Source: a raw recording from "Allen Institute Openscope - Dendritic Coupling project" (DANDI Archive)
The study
Awake head-fixed mice, free to run on a wheel, were habituated to Gabor-patch sequences and natural movies whose patterns were violated in later sessions. A dual-beam two-photon mesoscope imaged two depths at once, to ask whether coupling between apical dendrites and cell bodies depends on how well visual input matches predictions.

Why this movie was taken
It is one recording of many, not chosen for what it shows, with movies only in the habitual forward direction. Male mouse 660986 (Rbp4-Cre;Camk2a-tTA;Ai93, 80 days), primary visual cortex; GCaMP6f in layer 5 pyramidal neurons brightens when calcium rises. Left: nominal 19 µm, aimed at apical dendrites. Right: nominal 363 µm, aimed at cell bodies. A bright cell can ghost at the same spot in the other panel. 160 frames, 0 to 42.55 s; 11.2 Hz raw, 3 frames averaged, so brief events are blurred. Motion-corrected and denoised by the authors; fixed contrast set separately per panel, gamma 0.7; scale not recorded. Movies: 'flower' 0.8-9.8 s, 'Touch of Evil' 10.8-19.8 and 20.8-29.8 s, 'worms' 30.8-39.8 s, 'Touch of Evil' from 40.8 s; 1 s blanks between. The mouse runs throughout (2.1 s means 10-37 cm/s).

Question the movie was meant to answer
How does calcium activity in each plane vary over time, and is it related between planes, to the movies or to running?

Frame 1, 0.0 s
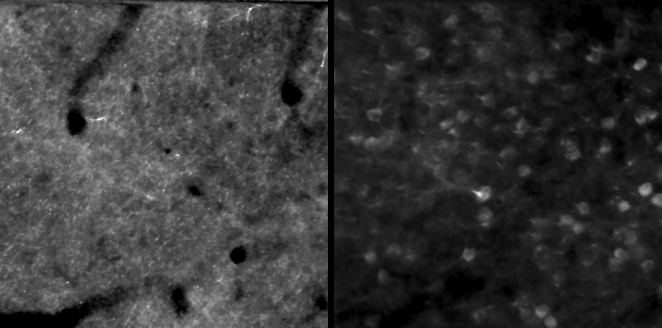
Layer 5 pyramidal neurons, the main output cells of visual cortex, are filmed here at two levels. Their cell bodies integrate input and fire, while their apical dendrites climb to just beneath the brain surface, where the tufts receive long-range feedback and modulatory input. In other work, somatic spikes travel back up the apical trunk, and tufts can also generate their own calcium spikes that promote burst firing, so the two compartments may be coupled or act separately. The experiment asks how that coupling depends on visual prediction. This stretch has only forward movies, so it samples the expected condition.

In this frame, before 'flower' begins, the running animal's superficial plane is a dense felt of fine dendrites and probable spines, interrupted by unlabelled blood vessels, some running along the surface and others cut across as dark discs. A few short branches stand out, one beside a vessel. In the deep plane, scattered somata appear, several as rings because GCaMP6f is largely excluded from the nucleus. One cell is brightest where a process leaves its soma, which probably reflects elevated calcium, though strong expression would look the same. A single frame cannot separate these, nor show which tuft belongs to which soma.

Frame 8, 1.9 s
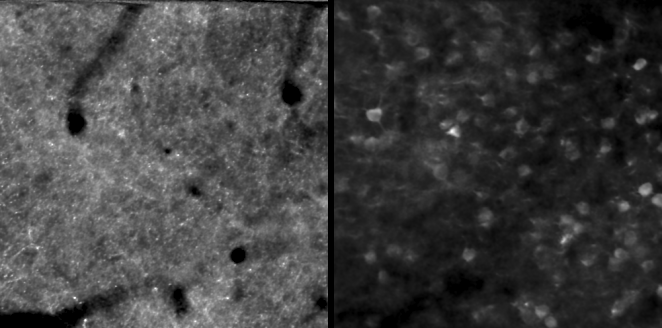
Layer 5 neurons fire sparsely and at different times, each calcium rise probably reporting a short burst of spikes. The cell that was bright at its process has dimmed within half a second, so its signal was a decaying calcium transient, not just strong expression. A second soma then flares along with its proximal dendrites, as expected if spikes invade them, and a few other cells brighten with it. This begins just before 'flower' starts, so the movie cannot have triggered it. The flare fades over about a second, a decay set by calcium clearance and GCaMP6f kinetics. A triangular soma peaks about 0.8 s into 'flower', but one event does not establish a visual response.

In the superficial plane, the branches lit at the start have gone dark by about 1 s and a few others begin to glow faintly by 1.9 s, so individual tuft branches also have transients. The soma-shaped glows there are ghosts of the two active cells, not coupling.

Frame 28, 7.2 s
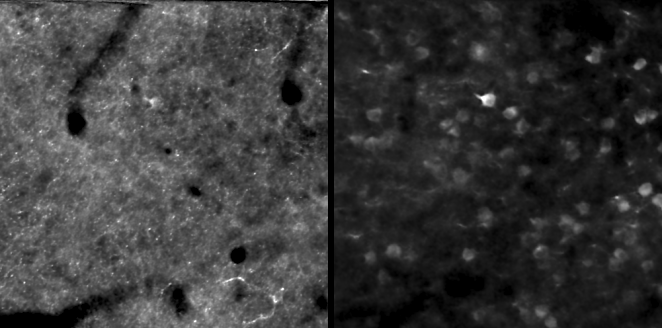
Activity in the layer 5 population passes from cell to cell while 'flower' plays, and tuft calcium now rises along whole branches. The first spread comes at 2.1 s, 1.3 s into the movie, when branches in several places light up as a cell beside the triangular neuron flares. A forked dendrite lights up near a vessel by 3.5 s, widely separated branches peak at 4.3-4.5 s and another set follows at 5.4 s. Most have faded by 6.4 s; new branches peak at 7.0 s and are already dimming at 7.2 s. Long continuous stretches probably reflect back-propagating spikes or dendritic calcium spikes, rather than input to single spines. Branches that light together could belong to one neuron or several.

In the deep plane, several somata flare at 3.7 s and others at 4.5 s. Two neighbours are bright at 6.4 s, but only one stays bright at 7.2 s, so each follows its own time course.

At 5.4 s the tufts are vivid while somata are modest; at 6.4 s this reverses. That does not show decoupling, since the parent somata may lie outside the imaged plane. Compact superficial glows matching active somata are ghosts. Because 'flower' and running both continue throughout, neither simply switches these events on.

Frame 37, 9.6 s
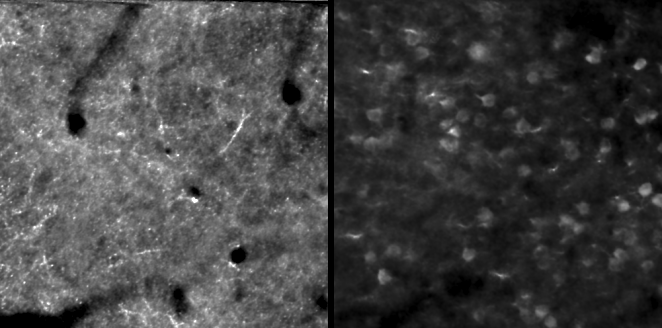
Layer 5 activity goes from a lull to a widespread dendritic event. The tuft branches still lit at 7.2 s vanish within about 0.3 s, while the long-lasting soma decays more slowly toward baseline. From 8.6 s, calcium rises in neighbouring somata one after another: one flares first, a triangular cell peaks near 9.1 s, and the cell just below brightens by 9.6 s. Such staggering fits separate spike bursts but does not show that one cell drives the next.

Between 9.1 and 9.6 s, tuft branches light up across much of the superficial plane, while several thin processes, probably dendrites, brighten in the deep plane, with few strong somatic flares. Shared feedback or arousal-related input could recruit many neurons together, as could a particular 'flower' scene. A small focal shift remains possible, although stable vessels and somata argue against a large one. The surge precedes the end of 'flower' at 9.8 s, so it is not an offset response.

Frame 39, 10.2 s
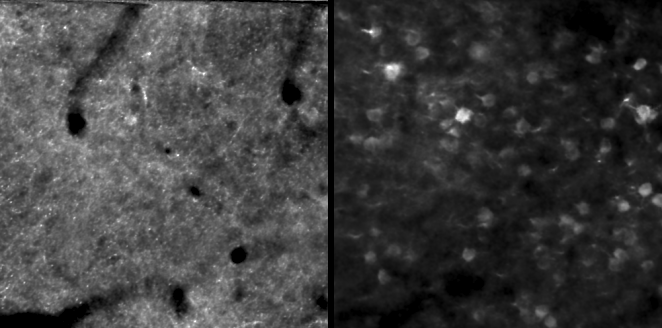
The layer 5 population moves from a widespread dendritic event to strong firing in a few cell bodies as 'flower' gives way to the blank at 9.8 s. The lit tuft branches dim by 9.9 s and are mostly gone by 10.2 s, along with the bright thin processes in the deep plane. That shared decay, with vessels and somata in place, favours a calcium event over a focal shift.

One soma flares by 9.9 s and stays bright. By 10.2 s a second soma ignites just above the fading triangular cell, and others brighten with attached processes, probably proximal dendrites carrying calcium from the same bursts. These could be responses to the movie's offset, but one transition in continuously active cells cannot show that; later blanks will test it.

Tufts peaking before these somata does not mean they drove them, since no branch can be traced to its cell. Only a few new tuft segments light up, and two round superficial glows match active somata, so they are ghosts.

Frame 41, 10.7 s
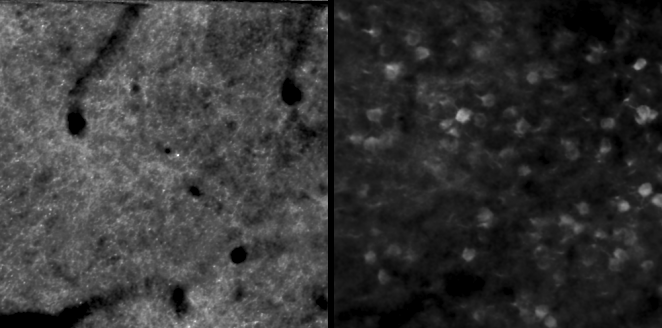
Layer 5 neurons quiet down during the second half of the blank, with earlier transients decaying and no strong new ones starting. The soma that flared first, by 9.9 s, is already fading at 10.4 s, while the cell above the triangular neuron stays bright and dims clearly only by 10.7 s. This order matches their staggered onsets, and the gradual fall probably reflects calcium clearance and slow GCaMP6f decay after firing has dropped.

The few lit tuft segments, including the one beside a small vessel, weaken and vanish by 10.7 s, leaving the superficial felt near baseline. The two round ghosts fade along with their somata.

The mouse is still running, so locomotion alone does not sustain these events. Loss of visual drive could contribute, but a similar lull occurred during 'flower', so the blank need not be the cause. Any offset response would have been brief. This quiet state provides a useful baseline just before 'Touch of Evil' begins at 10.8 s.

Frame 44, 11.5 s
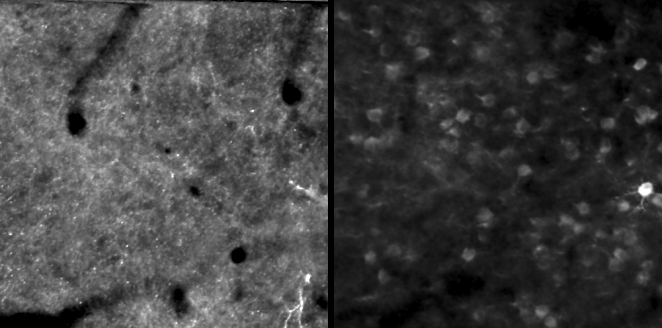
Layer 5 activity resumes soon after 'Touch of Evil' starts at 10.8 s, now with a soma and tuft branches rising together. At 11.0 s both planes are still quiet. By 11.2 s a soma near the edge of the deep plane and two superficial branches have begun to brighten, and by 11.5 s all three are vivid. The soma's proximal dendrites light too, as expected if a spike burst invades them, while the cell above the triangular neuron keeps fading.

The forked branch glows along its length, which fits back-propagating spikes or a dendritic calcium spike. It could belong to the active soma, but no trunk links them, and the 0.27 s sampling cannot tell which compartment led. The other branch meets a diffuse glow that matches the soma's position and is probably its ghost; the sharp beaded stretch beyond is more likely real dendrite. The fork's brightest knob also coincides with a faint deep glow, so that pair is not evidence of coupling.

The timing allows a response to the movie's onset, which the repeat at 20.8 s can test.

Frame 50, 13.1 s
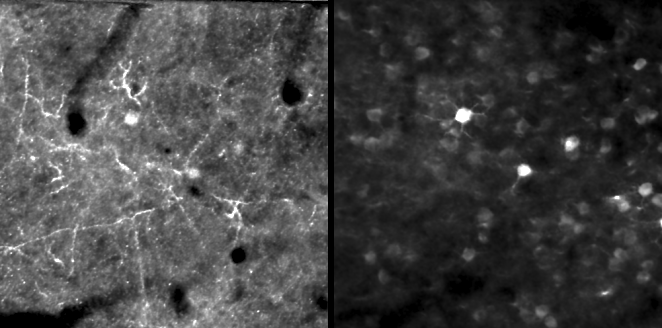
Layer 5 activity falls into a brief lull and then surges in both planes together, about 2 s into 'Touch of Evil'. The earlier forked tuft is gone by 12.0 s while the edge soma fades more slowly. Thin dendrites can clear calcium faster than somata, but the two may simply be different cells.

Small segments flicker beside a vessel at 12.3 s. At 12.6 s a long dendrite and a short fork light up, as one soma just begins to brighten. By 12.8 s that soma and a second are vivid amid many tuft branches. By 13.1 s a third soma and a branched tuft curling round a vessel have brightened while the long dendrite dims, so the surge is staggered rather than one synchronous switch.

Near-coincident onsets fit back-propagating bursts or shared input to tufts and somata, but no trunk links them. The round superficial glows are ghosts of the three somata; the sharp branches have no such deep counterpart. If the scene drives this, it should recur near 22.6-23.1 s.

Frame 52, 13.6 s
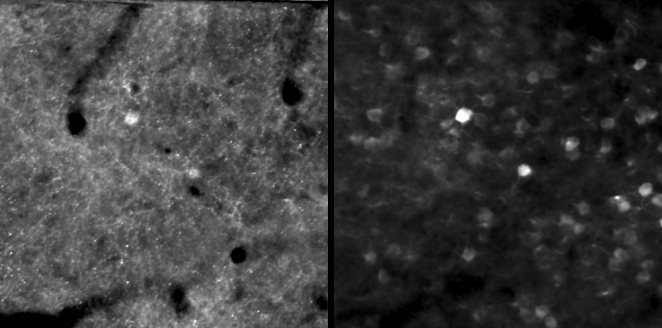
The layer 5 surge ends in the tufts before it ends in the cell bodies, although 'Touch of Evil' and running continue. Tuft calcium falls in the order it rose: the long dendrite is already faint at 13.4 s, while the branched tuft curling round the vessel is still vivid and collapses only by 13.6 s. Of the three active somata, two stay bright, and the third, which flared last, dims sooner, so somatic decay does not follow onset order.

The brightest soma now gives a comparison within one cell: its proximal dendrites fade almost completely by 13.6 s while the soma still glows. This supports faster clearance in thin processes, probably because their high surface-to-volume ratio helps pumps remove calcium, although dim processes also drop from view sooner and a clipped soma can hide its decline. A lingering soma beside dark tufts is therefore not evidence of decoupling.

The round superficial glows outlast every nearby branch and persist with their somata, strengthening the ghost reading.

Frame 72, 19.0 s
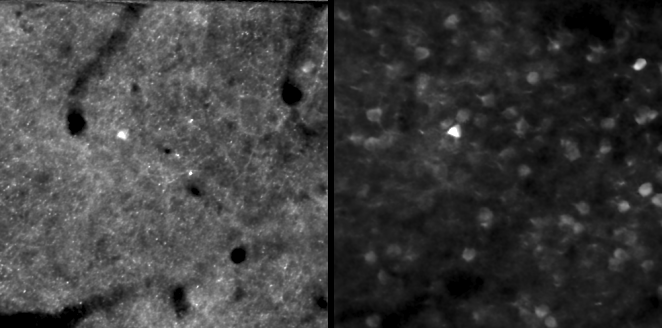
Layer 5 activity moves on through new tufts and somata during 'Touch of Evil', with a brief lull near 17.1-17.4 s. The cell that dominated the last surge holds a plateau to 14.4 s, dims, then brightens again at 15.5 s together with the cell just below the triangular neuron, and fades by 17 s. Clearance alone cannot give a plateau and a second rise, so it fired repeatedly.

The most interesting pair is a bent tuft branch and the soma directly beneath it. The branch is faint at 15.5 s and nearly at its peak at 15.8 s; the soma is dim at 15.5 s, less than half risen at 15.8 s and peaks at 16.1 s. The soma's ghost falls on the bend, but the limbs beyond it show the same lead. This could be dendritic initiation, though somatic signals also rise more slowly than dendritic ones in single layer 5 cells [PMC6974354], and ownership remains unproven.

At 17.7 s a branched tuft beside a vessel ignites with other branches while several somata brighten only modestly, consistent with an out-of-plane parent or a local dendritic spike. It is fading by 18.2 s. The triangular cell then fires again from 18.5 s and is still bright at 19.0 s, with its ghost above. It also fired during 'flower', so it is not tied to one movie. Scene driving predicts repeats near 25.8, 27.7 and 28.5-29.0 s.

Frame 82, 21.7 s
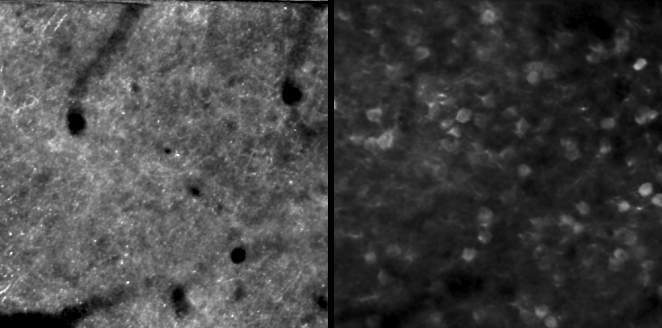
Layer 5 neurons quiet through the blank, then calcium rises in many dendrites and a few somata after 'Touch of Evil' restarts at 20.8 s. The triangular cell is largely dim by 19.8 s, and its superficial ghost disappears with it. Another soma flares with an attached process at 19.5 s, before the movie ends, and decays by 20.3 s. No strong flare accompanies the blank in these frames, which weakens a general offset response, although 'flower' could still have its own.

Two somata brighten faintly at 20.9 s but dim by 21.1 s. By 21.7 s several separate tuft groups along one side of the superficial plane are lit, as are thin deep processes, the ring-shaped cell above the triangular neuron and a few other somata. The timing fits onset drive or shared feedback, yet the vivid edge soma of 11.5 s does not visibly return, although its slow decay should have left a glow. That argues against a reliable onset response in that cell, while population recruitment remains possible.

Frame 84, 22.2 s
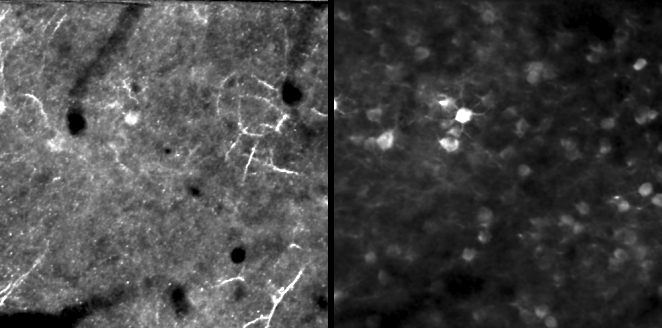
Layer 5 activity builds into a staggered burst in both planes, about 1.4 s into the repeat of 'Touch of Evil'. By 21.9 s calcium surges in the ring-shaped cell above the triangular neuron and in a second soma some distance away. By 22.2 s the second has begun to dim, while the first shows fine proximal dendrites and the cell just below the triangular neuron ignites. The triangular neuron itself stays modest, so these close neighbours do not fire as a unit.

In the superficial plane, branches curling beside a vessel surge by 21.9 s and peak at 22.2 s; a thicker branched dendrite rises later. The curling branches are largely those that lit at 17.7-18.2 s, so the same tuft is recruited again as a set, probably by its own neuron's bursts. Neither lies above a strongly active soma, so their parents are probably elsewhere. The round superficial glows are ghosts.

That tuft fired 6.9 s into the first showing but 1.1 s into this one, so no scene locks it. The ring-shaped cell also flared early in the first showing, at 1.8-2.0 s, so it could prefer this opening with loose timing. Shared feedback or arousal could contribute; the 22.6-23.1 s prediction remains untested.

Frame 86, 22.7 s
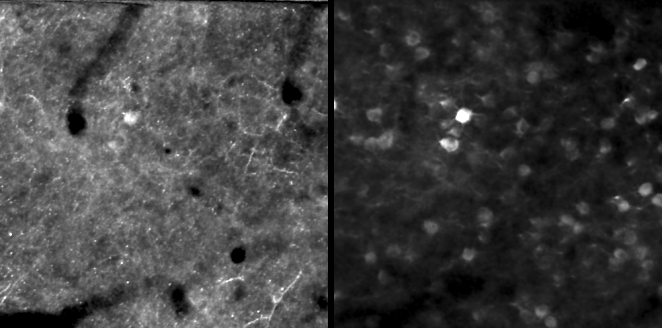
The layer 5 burst now collapses in the tufts while two cell bodies hold their calcium, repeating the end of the first surge. The branches beside the vessel and the thicker dendrite are still vivid at 22.5 s but only faint outlines by 22.7 s. A small tuft around another vessel is lit at 22.2-22.5 s and fades with them; it is the tuft that lit at 13.1 s, and both times the ring-shaped cell almost beneath it was firing. That repeat makes the cell a candidate parent, though still without a trunk. Such closely timed decay across tufts suggests that a shared drive has ended, with quick clearance from thin processes.

The ring-shaped cell and the cell below the triangular neuron stay bright, either still firing or clearing a large load, while the more distant soma keeps dimming, as does its ghost. A quiet soma brightens by 22.5 s and holds, its nucleus dark, with no matching tuft above, so recruitment continues weakly.

At the matching moment of the first showing, tufts were igniting; here they are fading. That weakens scene locking, although the predicted window runs to 23.1 s.

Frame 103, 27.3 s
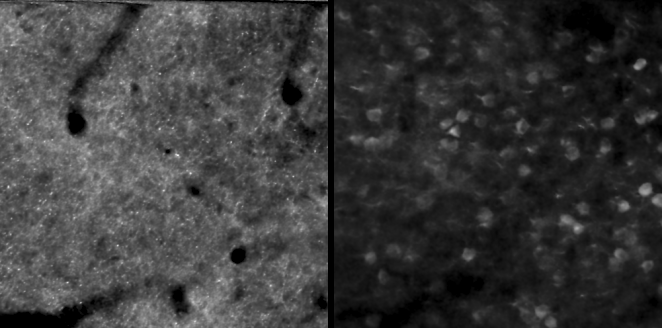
Layer 5 activity subsides and then recruits tufts and somata in a second, larger group of cells, about 3.3-4.4 s into the repeat. At 23.5 s the tufts are quiet and only earlier-active cells glow. The predicted 22.6-23.1 s surge left no newly bright somata, further weakening scene locking.

By 24.1 s tuft branches brighten in separate territories and one soma flares; the triangular neuron rises by 24.4 s. By 25.2 s many branches are vivid, the cell below the triangular neuron reignites, and a distant angular soma lights with its processes. The ring-shaped cell holds about 80% of its peak to 24.1 s, edges up by 24.6 s and only then decays; it halved within 0.3 s after its 10.2-10.4 s event, so this plateau needs continued firing. Two branch sets lit at 25.2-25.4 s, a diagonal dendrite and a fork, also lit at 4.5-4.8 s during 'flower', so they are not tied to one movie. Most tufts have dimmed by 25.7 s while these somata stay bright, the usual order. Shared drive, probably feedback or arousal, could recruit such scattered cells; the compact glows are ghosts.

A pair of touching somata brightens later, with a slender tuft branch lit at 26.5-26.8 s. The predicted bent tuft and vivid soma beneath it do not visibly return. By 27.3 s both planes are near baseline despite continued running.

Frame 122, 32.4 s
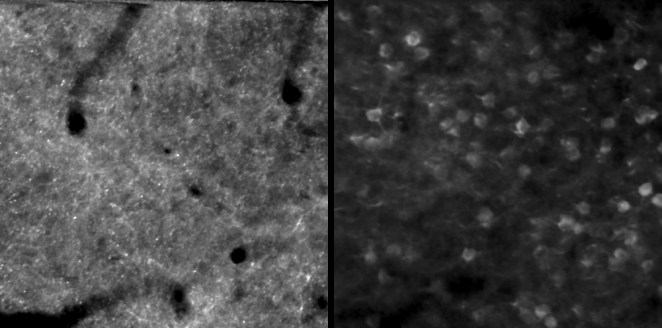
Layer 5 activity stays low through the rest of 'Touch of Evil' and the blank, then spreads modestly through both compartments soon after 'worms' starts at 30.8 s. The tuft beside a vessel predicted near 27.7 s does not appear, and the triangular cell fades instead of firing near 28.5-29.0 s, so neither event repeats with its scene. One soma flares abruptly at 29.2 s and decays through 30.0 s; because it rose before the movie ended, it is not an offset response.

Both planes are quiet at 30.8 s. By 31.3-31.6 s, separate tuft branches, two strongly lit somata and thin deep processes have brightened. By 32.4 s most of those tufts have faded and the angular soma is dimming, while a neighbour of the other active soma takes over and new branches light near the field's edge.

The second half of every blank so far has been quiet, and recruitment has followed the last three onsets by roughly 0.4-0.9 s, in largely different cells. That favours a population-level drive from the movies, perhaps visual or feedback, although similar surges mid-movie mean the onset timing itself could be chance.

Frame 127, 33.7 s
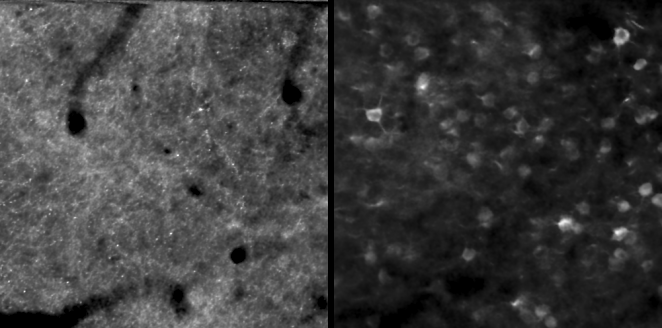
Layer 5 activity swells into another staggered wave, about 1.8-2.4 s into 'worms', and again leaves the tufts first. One soma of a touching pair and another near mid-field rise by 32.6 s. By 32.9 s long branches are vivid across one territory, and a dendrite beside a distant vessel follows. By 33.2 s a ring-shaped soma with its process, a cell far from it and a third soma flare, while another tuft ignites. The first territory fades by 33.5 s and nearly all these branches are gone by 33.7 s, yet several of the somata still glow. A new soma with fine processes and a short beaded branch then light up.

This spread suggests overlapping bursts under a shared drive, perhaps feedback or arousal, rather than one synchronous switch. Coming so soon after the previous wave, it makes the onset timing less distinctive. The touching pair and ring-shaped cell cast superficial ghosts, and a curved deep process overlaps part of one lit branch, so that segment is insecure too.

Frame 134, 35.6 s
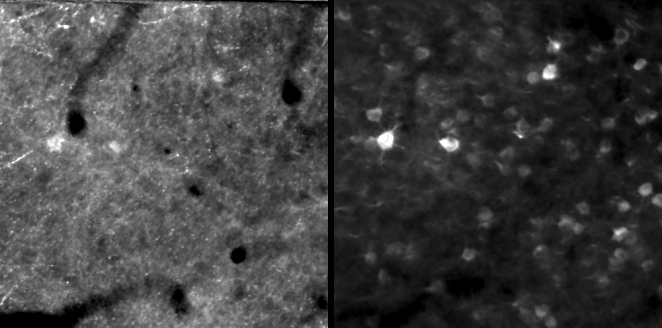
Layer 5 activity subsides and is then rebuilt by different cells, about 4.5 s into 'worms'. The beaded branch extends into a long forked dendrite at 34.0 s, just as the soma with fine processes peaks. The dendrite is mostly dark by 34.3 s while that soma is still bright, the usual order, though no trunk joins them. Another branch glows faintly at 34.8 s, and the tufts are quiet by 35.1 s.

The cell just below the triangular neuron rises to 34.5 s, dips at 34.8 s and climbs higher by 35.6 s, so it probably fired at least two bursts. The soma under the bent tuft of 15.8 s also fires at 34.5 s, about half as strongly, yet that tuft stays dark. Either weaker firing did not invade the tuft or the tuft belongs to another cell.

At 35.3 s, tuft branches ignite in separate territories as two nearby somata flare. A neighbour of the soma with fine processes is only starting to rise, then shows vivid radiating dendrites at 35.6 s, 1.6 s after that soma peaked, too slow for one directly driving the other. A straight superficial dendrite is already vivid at 35.3 s, before the neighbour peaks, so it is no ghost. It stayed dark when the neighbour flared at 21.9 s, which makes a different parent likely.

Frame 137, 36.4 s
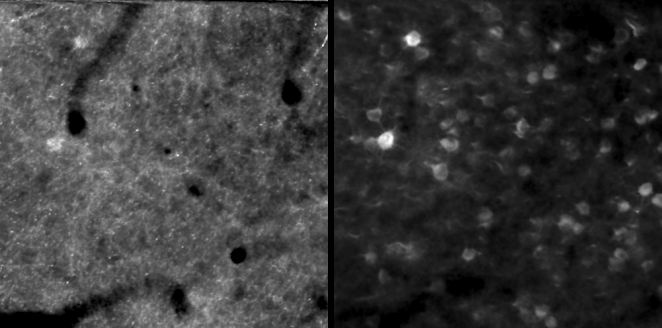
Layer 5 activity passes to another set of cell bodies as the tuft wave ends, about 5-5.6 s into 'worms'. The separate tuft branches and the straight dendrite largely fade by 35.9 s, while the soma with radiating dendrites stays bright through 36.4 s even as its processes dim, the usual order. Its neighbour, which rose first, falls clearly by 36.1 s.

Two quiet somata flare in turn: one is already rising at 35.9 s, with a thin beaded process that could be a dendrite or axon, and a second, with a stout process, is only faint then. Both peak near 36.1 s and start to fade, probably after brief bursts. No vivid tuft lies above either; the compact glow over the first is its ghost. A superficial dendrite at the field's edge does brighten, probably from a parent elsewhere.

Mid-field, a short process is bright at 35.6 s and fades before the soma touching it rises at 36.1 s. Local dendritic calcium could precede firing, but the process may belong to another cell.

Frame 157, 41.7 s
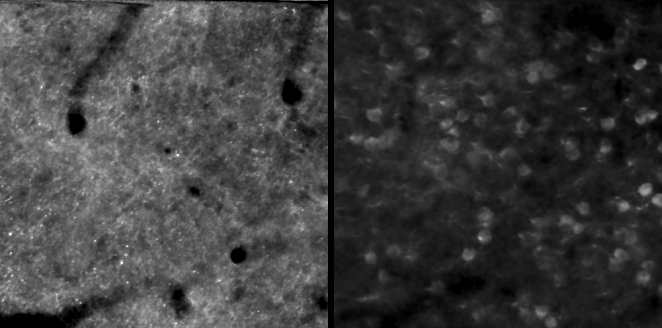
Layer 5 activity peaks in one more broad wave about 6.4 s into 'worms', then sinks into a quiet stretch of nearly 4 s in the tufts, as long as the one before 'worms'. At 37.2 s, long tuft branches light in separate territories while two somata flare. One lies beside the soma with radiating dendrites, which is already dimming, so adjacent cells again fire in turn. Both active somata cast ghosts, making nearby branches insecure, but the long fork below has no bright deep counterpart.

By 38.3 s those branches are gone while one soma still glows, the usual order. Only small groups of tuft branches flicker until 39.9 s, and the rest of the blank is quiet in both planes, like every earlier one, which gives no support for a strong offset response and suggests that losing the movie lowers activity.

At 41.7 s, 0.9 s into 'Touch of Evil', a few somata brighten modestly and superficial puncta appear in one region, probably spines, boutons or dendrites cut across. No long branch lights up. This weakens the prompt onset drive I favoured earlier, and since the mouse is still running, locomotion alone does not sustain the waves.

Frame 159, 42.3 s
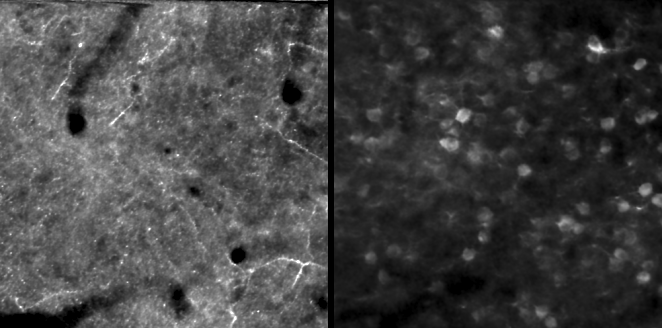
Layer 5 activity rebounds in both planes within one 0.27 s step, about 1.5 s into 'Touch of Evil'. At 42.0 s the tufts hold only puncta, and deep activity is modest, mainly a small soma cluster. By 42.3 s branches glow in separate territories as several scattered somata flare; that cluster has dimmed. So many lit branches favour shared feedback or arousal-related drive, although a slight focal shift could exaggerate it, since some puncta and fine deep processes vanish in the same step.

The thick forked dendrite near a vessel overlies no strongly active soma, so its signal is secure. It is the fork that lit at 3.5-3.7 s during 'flower', and the diagonal dendrite also lit at 4.5 and 25.2 s, so these branches are recruited as fixed sets by different movies. The straight segment ending over a flaring soma is less secure.

A cell just above the triangular neuron and the one below brighten while it stays modest, resembling 1.4 s into the second showing. In the first showing the upper cell flared at 1.8-2.0 s without the lower one, so it has now fired early in all three showings, with timing too loose to call scene locking. My 41.7 s doubt about onset drive was premature: recruitment came, only later than before. Neither compartment's leading role is resolved.

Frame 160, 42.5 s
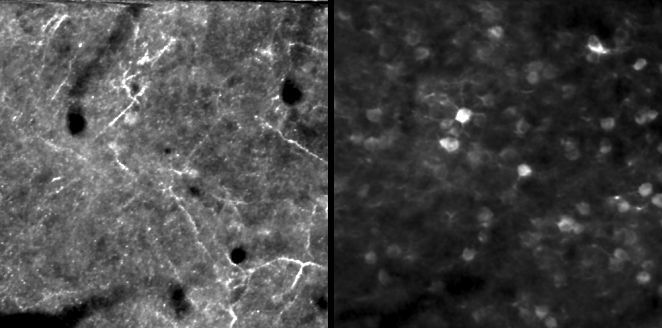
Layer 5 activity is still building when the recording ends, about 1.7 s into 'Touch of Evil', and recruitment is now stronger in the tufts than in the cell bodies. Calcium spreads through a branched tuft around a small vessel, and a long beaded dendrite and several other branches brighten, while the thick fork stays bright. This growth, with vessels in place, favours a real wave over a focal shift.

In the deep plane, the cell just above the triangular neuron brightens with fine radiating dendrites, and a distant soma strengthens, but several others hold or dim. The round glows above the brightest somata are ghosts. The branched tuft is the one that lit at 13.1 and 22.2-22.5 s, and each time this cell, almost beneath it, was firing. That makes the cell its best-placed candidate parent, although the cell also fired at 15.5 s without it and no trunk is seen. The straight segment I called insecure passes beside the ghost and crosses the tuft; it lit before the tuft here and was dark at 13.1 s, so it is real dendrite, probably of another neuron.

Overall, recurring waves link the planes loosely in time and subside around each blank, without reliable locking to single scenes. Continuous running does not explain their timing, and shared feedback or arousal remains a guess.

